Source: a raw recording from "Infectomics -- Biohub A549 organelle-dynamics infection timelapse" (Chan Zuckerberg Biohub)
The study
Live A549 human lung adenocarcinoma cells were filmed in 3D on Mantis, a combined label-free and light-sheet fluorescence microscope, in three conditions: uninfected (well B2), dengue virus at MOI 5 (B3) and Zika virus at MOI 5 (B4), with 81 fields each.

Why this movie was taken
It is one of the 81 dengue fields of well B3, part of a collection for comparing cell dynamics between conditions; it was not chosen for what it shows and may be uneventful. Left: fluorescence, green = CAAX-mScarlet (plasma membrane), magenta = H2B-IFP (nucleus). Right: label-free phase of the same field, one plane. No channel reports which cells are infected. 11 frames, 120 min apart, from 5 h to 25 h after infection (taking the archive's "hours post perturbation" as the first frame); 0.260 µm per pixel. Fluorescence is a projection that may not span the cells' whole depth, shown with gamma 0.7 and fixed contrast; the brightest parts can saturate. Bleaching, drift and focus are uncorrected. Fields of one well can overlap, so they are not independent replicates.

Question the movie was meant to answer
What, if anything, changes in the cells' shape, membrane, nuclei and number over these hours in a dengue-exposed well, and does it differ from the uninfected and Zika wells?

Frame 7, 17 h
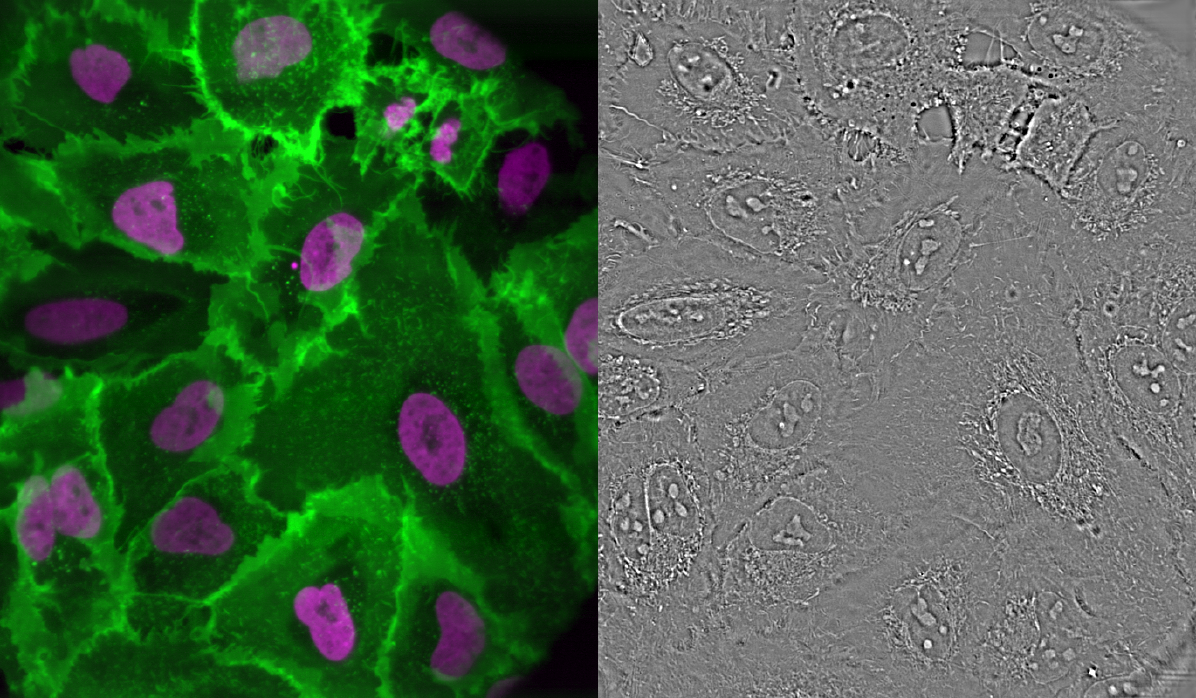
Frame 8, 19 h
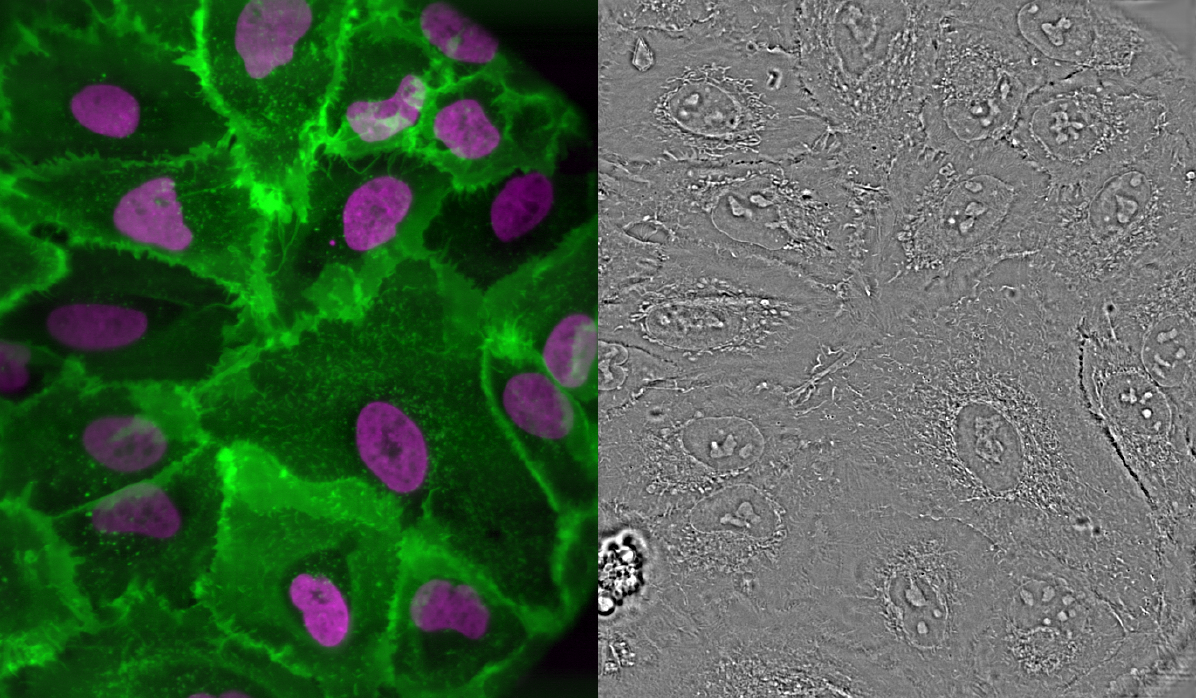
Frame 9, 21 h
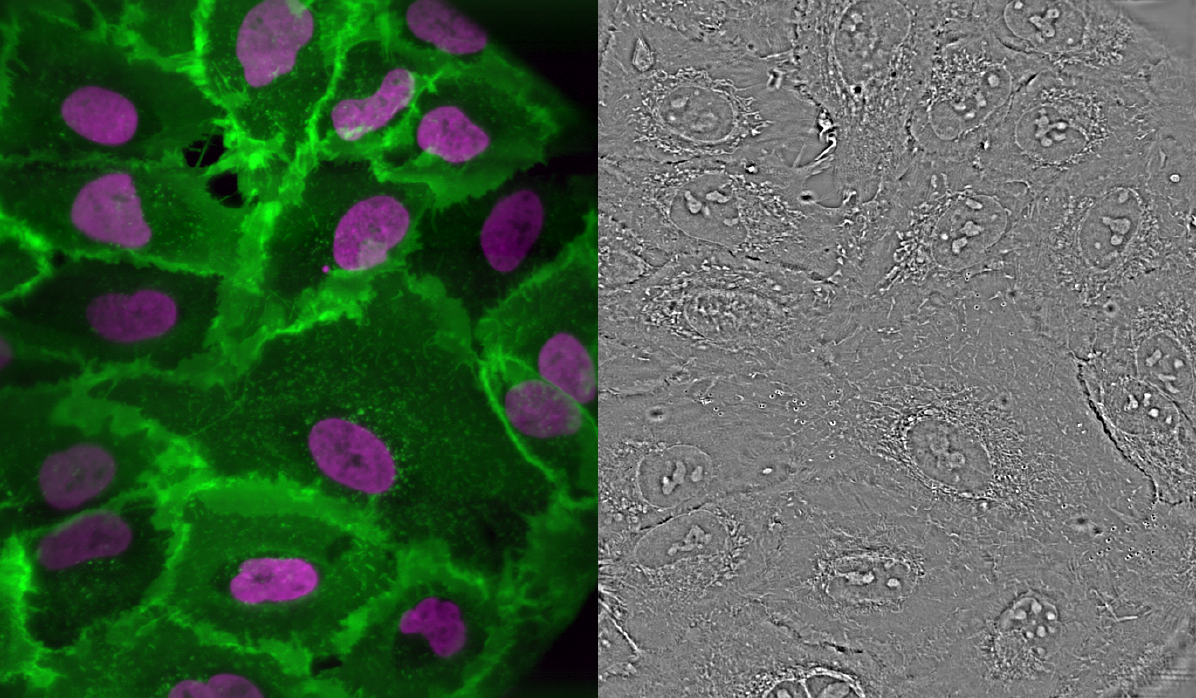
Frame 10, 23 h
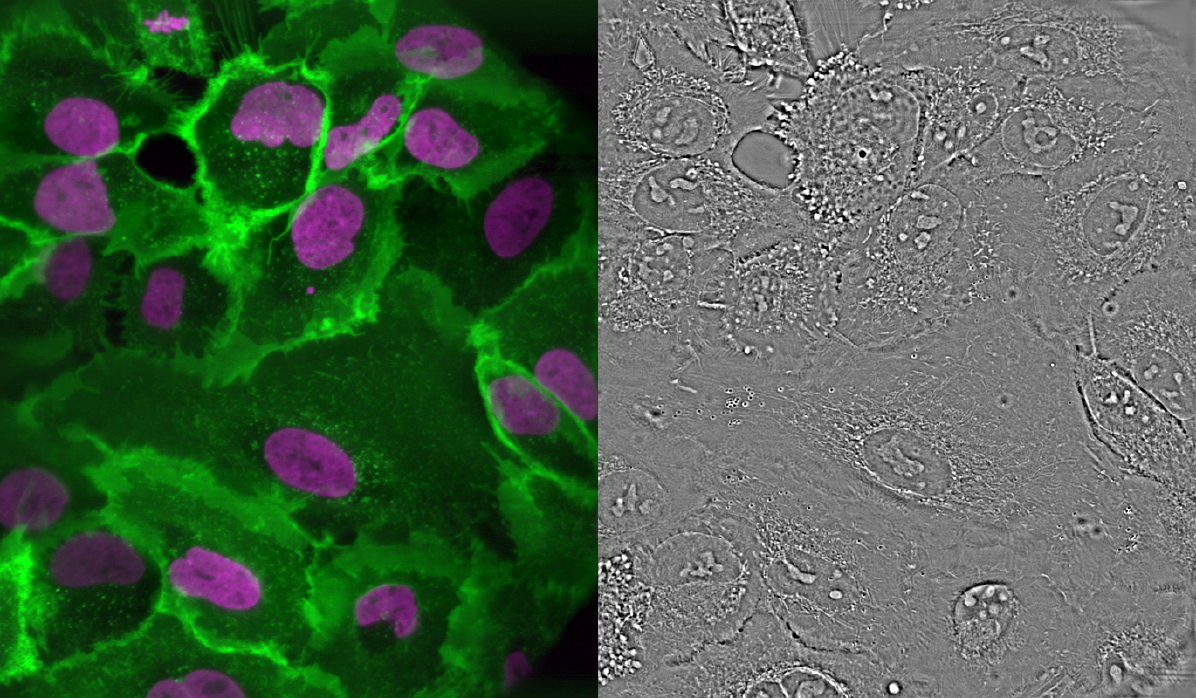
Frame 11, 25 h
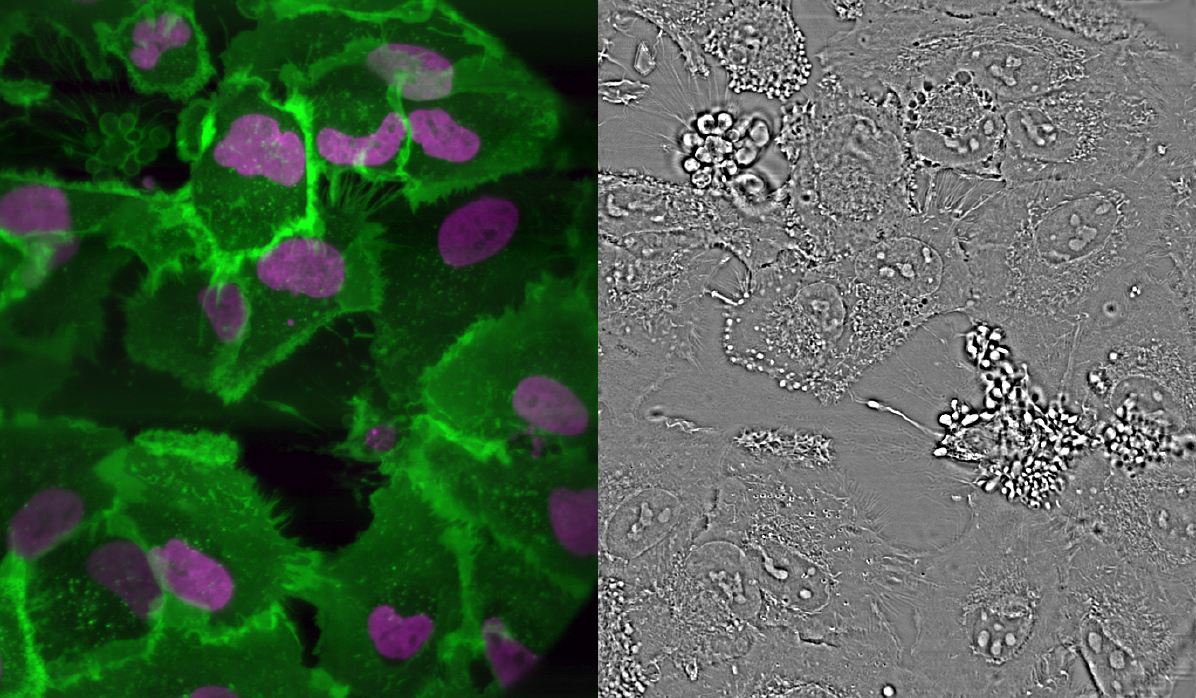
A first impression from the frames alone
Deaths cluster in the last two hours after 18 h without a clear death, while other cells still cycle. Frames: no clear death is visible from 5 to 23 h. Between 23 and 25 h the well-spread central cell collapses into refractile blebs with a small H2B remnant, and a separate CAAX-lined bleb cluster appears where an upper-left nucleus is lost. Until 23 h the central cell had a smooth nucleus and a broad lamella, so the visible collapse is abrupt. A mitotic cell and intact daughters are present at the same time. Inference: near-synchronous loss at separated sites suggests a shared clock, such as infection stage, or a shared stress, rather than one random death. No marker identifies infected cells.

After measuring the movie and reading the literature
Two late cell deaths in a dengue-exposed field
In this dengue-exposed field two lung cells clearly died between 23 and 25 hours, but a dead cell was already in view at 19 hours and another field of the same well lost its cells at a different time, so this looks like the scattered start of ordinary cell killing, with the virus as the likely but untested cause.

What the claim needs, and what could not be done, comes first. A shared infection clock needs infection and caspase labels, replicate wells and many fields. The data have no such labels and one well per condition, and only five other movies could be opened. The cause is therefore untested.

What is seen: two cells in this dengue-exposed field die between 23 and 25 h. The central, well-spread cell has a normal nucleus of 321 µm2 at 23 h. Two hours later its lamella has gone and blebs surround an H2B remnant of 31 µm2. At upper left a nucleus is lost and replaced by a rosette of membrane-lined blebs on retraction fibres. A third refractile patch may be another cell or fragments. Strong phase-contrast area rises from 955 to 29,059 px. Phase and fluorescence agree, so the projection, focus and display do not explain the collapse, though a projection of limited depth may understate the remnant chromatin.

What goes against the first reader: a blebbed body lies at the lower-left edge at 19 h, so deaths were not confined to the last interval. A metaphase plate and daughter nuclei at 23 h do show that other cells still cycle, but the metaphase cell appears single with a multilobed nucleus at 25 h.

Across movies, dead or dying cells are present in the 23 and 25 h frames in 2 of 2 other dengue fields and 1 of 1 Zika field, and in 0 of 2 uninfected fields. The first cluster at 23-25 h repeats in 0 of 2 dengue fields. Field 8004 has corpses from 7-15 h and its large cell has collapsed by 23 h. In 4004 most of the 25 h signal is vacuolated cells with intact nuclei, and the dead-body area does not rise from 23 to 25 h. The Zika field starts dying at about 15 h and its signal peaks at 19 h.

The simplest account is the scattered beginning of ordinary virus-associated death, with two events falling by chance in one frame. A well effect or background death remains possible, since virus and well are confounded.

The nearest paper opened, PMC3817122, reports prominent dengue-induced death of A549 at 48 h, with virus production peaking near 24 h. PMC3966871 reports little death at 28 h at the same MOI, which argues against a general effect here. PMC9431523 puts Zika-induced rounding of A549 near 24 h. What is left is a live view of a few early collapses: real but ordinary.

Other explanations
(1) Well-level effect unrelated to virus (handling, medium, density, light), about 20%. For: virus and well are fully confounded; corpses are present early in dengue 8004; the control fields started sparser (11-13 nuclear objects against 16-19 in the main field and 8004). Against: no late deaths in 2 of 2 uninfected fields with the same timing.
(2) Background A549 death plus chance, about 15%. For: 2 clear events only in the main field; a bleb cluster at the bottom edge of uninfected 7003 at 5 h. Against: dead cells late in 3 of 3 dengue fields and 0 of 2 uninfected, but fields of a well are not independent.
(3) A true shared clock or neighbour-triggered wave (infection stage, bystander signal), about 5%. For: 2, possibly 3, deaths in one interval. Against: so few events, 2-h sampling, the 19 h body, and different times in other fields.
(4) Imaging, focus or projection artefact: not supported as the source of the two collapses, because phase and fluorescence agree and neighbours keep their form.

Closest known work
Nearest: PMC3817122 (opened in passages): A549 with dengue at MOI 0.5 or 5; virus production peaks as early as 24 h, virus-induced death becomes prominent at 48 h, and death is 16.2% at MOI 5 in a 48 h assay. Same: cell line, MOI, virus, death. Differs: bulk endpoint assays, later prominent death, no live single-cell timing. Left as new: only the live view of a few earlier collapses.
PMC3966871 (opened in passages): A549 with DENV-2 at MOI 5; at 28 h no obvious morphological difference from mock, suggesting little cell death (data not shown). Same: system and nearly the same time. Differs: it reports little death, which goes against reading this as a general effect at 25 h; a small early minority or a strain or handling difference would reconcile them.
PMC9431523 (opened in passages): A549 with Zika MR766 at MOI 1; impedance starts to decline around 24 h, with cell rounding. Same: cell line, onset near 24 h. Differs: Zika, population readout.
PMC9640912 (opened, one passage): live-cell ER reporter in dengue infection, frames every 20 min for 20 h. Differs: infection and ER reporter; no death timing in the passage read.
PMC10476378 and PMC5829438 (not opened): dengue cytopathic effect in other cell types.

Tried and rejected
A more permissive phase-variance measure (local SD >55, small objects) picked up ruffles, rounded edges and lipid droplets in every movie, so a stricter RMS and size cut was used. That measure scores 0 in both controls at cut-off 75 and catches the corpses seen by eye, but it also flags vacuolated living cells (4004 at 25 h) and one dividing cell (main, 17 h), so areas are not death counts. Merged-nuclei counts do not resolve losses: 17 objects at 5 h and 15 at 25 h in the main field, against 12 to 18 and 13 to 21 (7003 at 12 at first) in the controls, where density and migration differ. Global registration in frame 11 is invalid. Synchrony was not tested statistically: 2-3 events at 2-h sampling cannot support a test. Deaths in the other movies were read by eye, unblinded, and nuclei there were not tracked.

